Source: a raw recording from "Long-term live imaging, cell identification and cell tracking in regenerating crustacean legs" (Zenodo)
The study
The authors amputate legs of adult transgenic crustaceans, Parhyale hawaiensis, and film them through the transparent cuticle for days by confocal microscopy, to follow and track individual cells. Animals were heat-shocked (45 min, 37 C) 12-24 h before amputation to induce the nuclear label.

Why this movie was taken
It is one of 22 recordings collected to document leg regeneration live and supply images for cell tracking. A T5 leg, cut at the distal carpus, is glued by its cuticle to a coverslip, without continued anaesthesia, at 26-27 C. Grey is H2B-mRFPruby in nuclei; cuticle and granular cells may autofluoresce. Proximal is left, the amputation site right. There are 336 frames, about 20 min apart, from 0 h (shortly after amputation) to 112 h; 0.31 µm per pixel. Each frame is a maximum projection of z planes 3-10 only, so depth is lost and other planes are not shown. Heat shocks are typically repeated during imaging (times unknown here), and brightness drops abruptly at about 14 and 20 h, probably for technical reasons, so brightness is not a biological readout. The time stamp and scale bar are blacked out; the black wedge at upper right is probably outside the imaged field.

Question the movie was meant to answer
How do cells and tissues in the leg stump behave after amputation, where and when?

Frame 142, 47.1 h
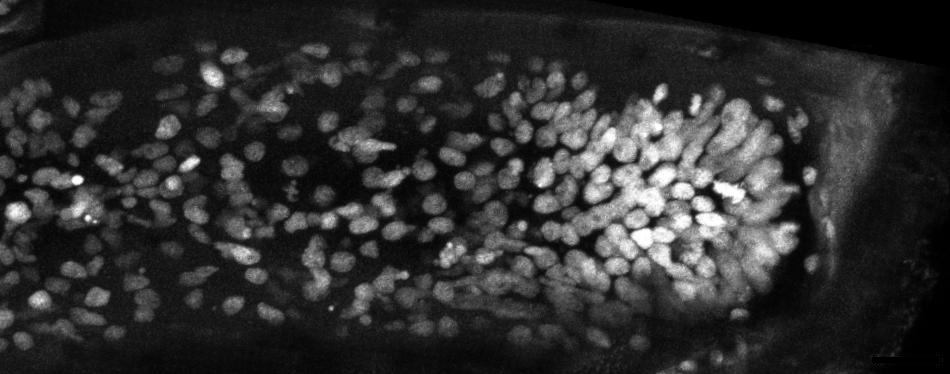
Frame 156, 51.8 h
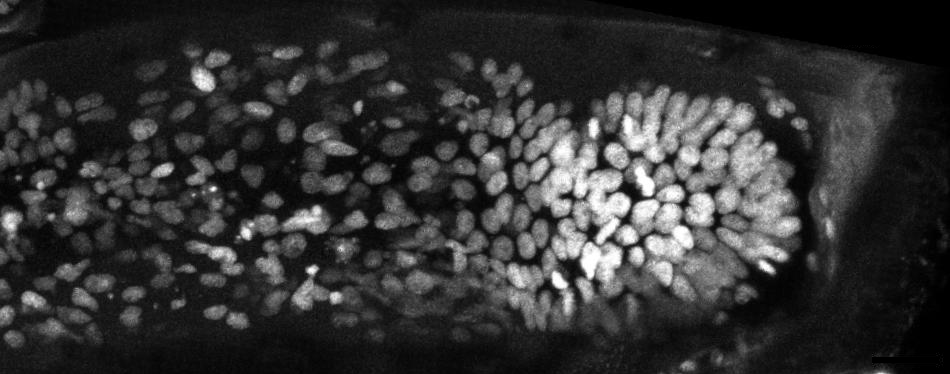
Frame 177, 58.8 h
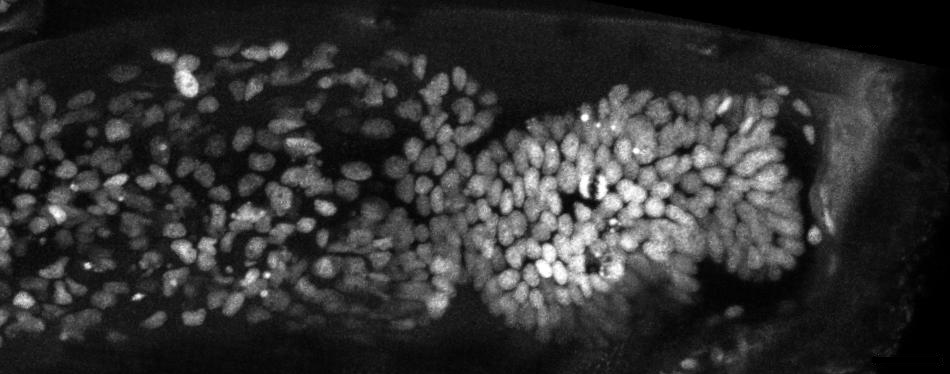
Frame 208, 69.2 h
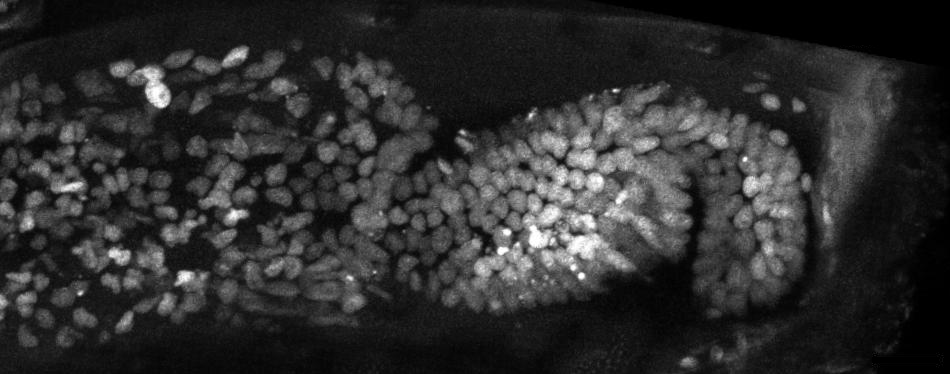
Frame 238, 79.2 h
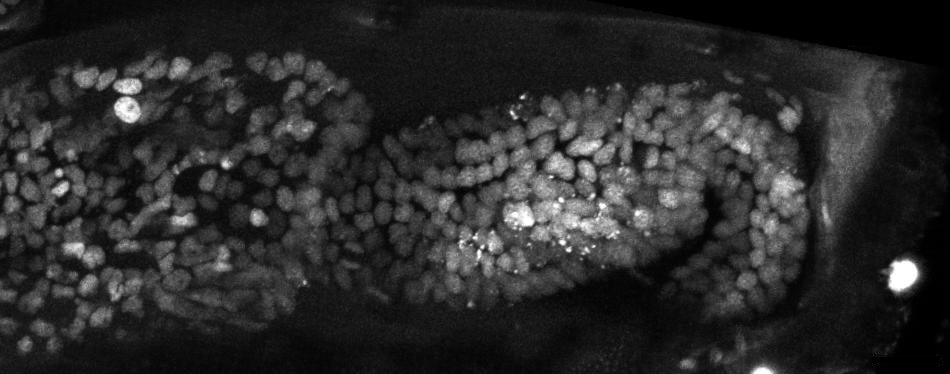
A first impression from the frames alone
The regenerate-stump constriction starts early and sweeps proximally faster than the nuclei behind it. Seen: a notch behind the distal dome is already visible at about 47.8-51.2 h, before the distal cleft (56.5 h) and earlier than my notes dated the proximal indentation. It then moves proximally all the way to about 89 h. Between about 48 and 58 h it moves several times further than the bright far-proximal nucleus, whose displacement is small. Inference: the constriction may be a travelling boundary that recruits proximal epidermis into the regenerate (detachment, columnarisation or both), not only a fixed joint carried back by growth or retraction. If so, the backward lengthening has two parts: a conversion front early and tissue displacement later. The alternative is steep local compression between the notch and the reference nucleus.

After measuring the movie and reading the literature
Leg notch moves with retracting stump cells
As a crustacean leg regrows inside its old shell, the groove between stump and new leg slides toward the body at about the speed of the stump cells beside it, so on the visible flank it does not seem to sweep through them and turn them into new leg.

Three limits come first. Whether cells cross at depth cannot be tested here, because each frame is a maximum projection of eight planes. Ten of 159 mid-depth tracks do cross the projected line. The second leg fits less cleanly than the first.

When a Parhyale leg is cut, a new leg grows inside the old shell. The first reader saw the groove between stump and regenerate appear early and travel much further than a bright nucleus in the proximal stump, and proposed a front that sweeps through stump epidermis and recruits it.

The observation holds. The groove is visible at 47-48 h, deepens, and moves about 81 um proximally, slowing after 85 h. Between frames 144 and 177 it moves about 3.5 times as far as the bright nucleus. The cuticle does not move.

The inference is not supported on the visible flank. A front must pass nuclei. Of 46 adjacent stump tracks, 40 move at 0.75 or more of groove speed, and one is as slow as the front idea needs. Of 15 starting before frame 161, when conversion should dominate, 14 keep up, with median ratio 1.21. None of 138 flank tracks crosses. Of these, 66 lie on the stump side; 7 would have crossed at the far nucleus's speed and 19 if motionless. Looser thresholds give one or two crossings. Nuclei lag slightly in frames 161-176.

The reference nucleus barely moves because speed falls smoothly toward the body, equal to 1-1.5% shortening per hour. This is the reader's own alternative, compression, spread along the stump. That it is compression of freed epithelium, and its cause, are inferred. Proximal movement is significant from 37-40 h, before the groove is visible.

Projection could hide cells passing underneath and could blur the oblique boundary: six early mid-depth crossers were already in or at the edge of the regenerate, four neck tracks remain ambiguous. It cannot by itself make flank nuclei match groove speed.

In li51-t4 the groove also precedes the cleft. There, 16 of 23 adjacent tracks keep up, five lag strongly, and two of 100 cross, in saturated tissue.

The source already dates the boundary to 43 h and the next to 56 h in this movie, and says that proximal tissues detach and retract at 40-85 h. Alwes 2016 describes the same retraction. What remains is a measurement against a travelling front on one flank of one leg, with weaker support from a second.

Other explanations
1. Travelling recruitment front (first reader's idea). Predicts nuclei passed by the notch. For: slight lag in frames 161-176; 5/23 slow tracks and 2/100 crossings in li51-t4. Against: in frames 144-161, when the front was proposed, 14 of 15 nuclei keep 0.75 or more of notch speed, median 1.21; 0 flank crossings where 7-19 of 66 were expected. About 5% as the main mechanism.
2. Minor cell entry through the neck or at depth. For: 10/159 mid-depth tracks cross. Against: overlaid, six early ones already lie in or at the edge of the bright regenerate mass, because the boundary is oblique there; four later neck tracks stay ambiguous. About 20% as a small contribution; not exclusive of the main reading.
3. Growth pushes the stump back, rather than the stump retracting. Stump reversal at frames 112-121 comes before the visible notch, which argues against push as the sole cause, but no force or perturbation was tested. Undecided.
4. Different structures or focus change mistaken for one notch: rejected by continuous outline and kymograph. About 2%.
5. Stage drift: rejected, the cuticle edge is stationary.

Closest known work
PMC12334163 (Cevrim 2025; passages opened): same movie, same events, in words and times. PMC5079749 (Alwes 2016; passages opened): epidermis detaches from cuticle and proximal, non-proliferating parts 'retract slowly towards the body wall'; by its caption Fig 7C shows proximal movement of four tracked clones. Cells roughly keep proximal-distal order, and old carpus cells contribute to both carpus and propodus (Fig 6B). Same: retraction carrying cells along. Left as new: only the notch-versus-nucleus comparison and the shortening rate. Five searches found nothing closer.

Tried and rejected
Phase correlation on cuticle strips gave spurious jumps; stationary cuticle in kymographs used instead. One 'crossing' in the first count was a static speck at y 21, outside the tissue; removed by limiting y. Most early mid-depth crossings came from drawing a vertical line across an oblique boundary. Automatic outline in li51-t4 failed before about frame 95 and at frame 110; notch start there was read by eye. I first gave 138 as the number of tracks that could cross; a check shows 66 on the stump side.

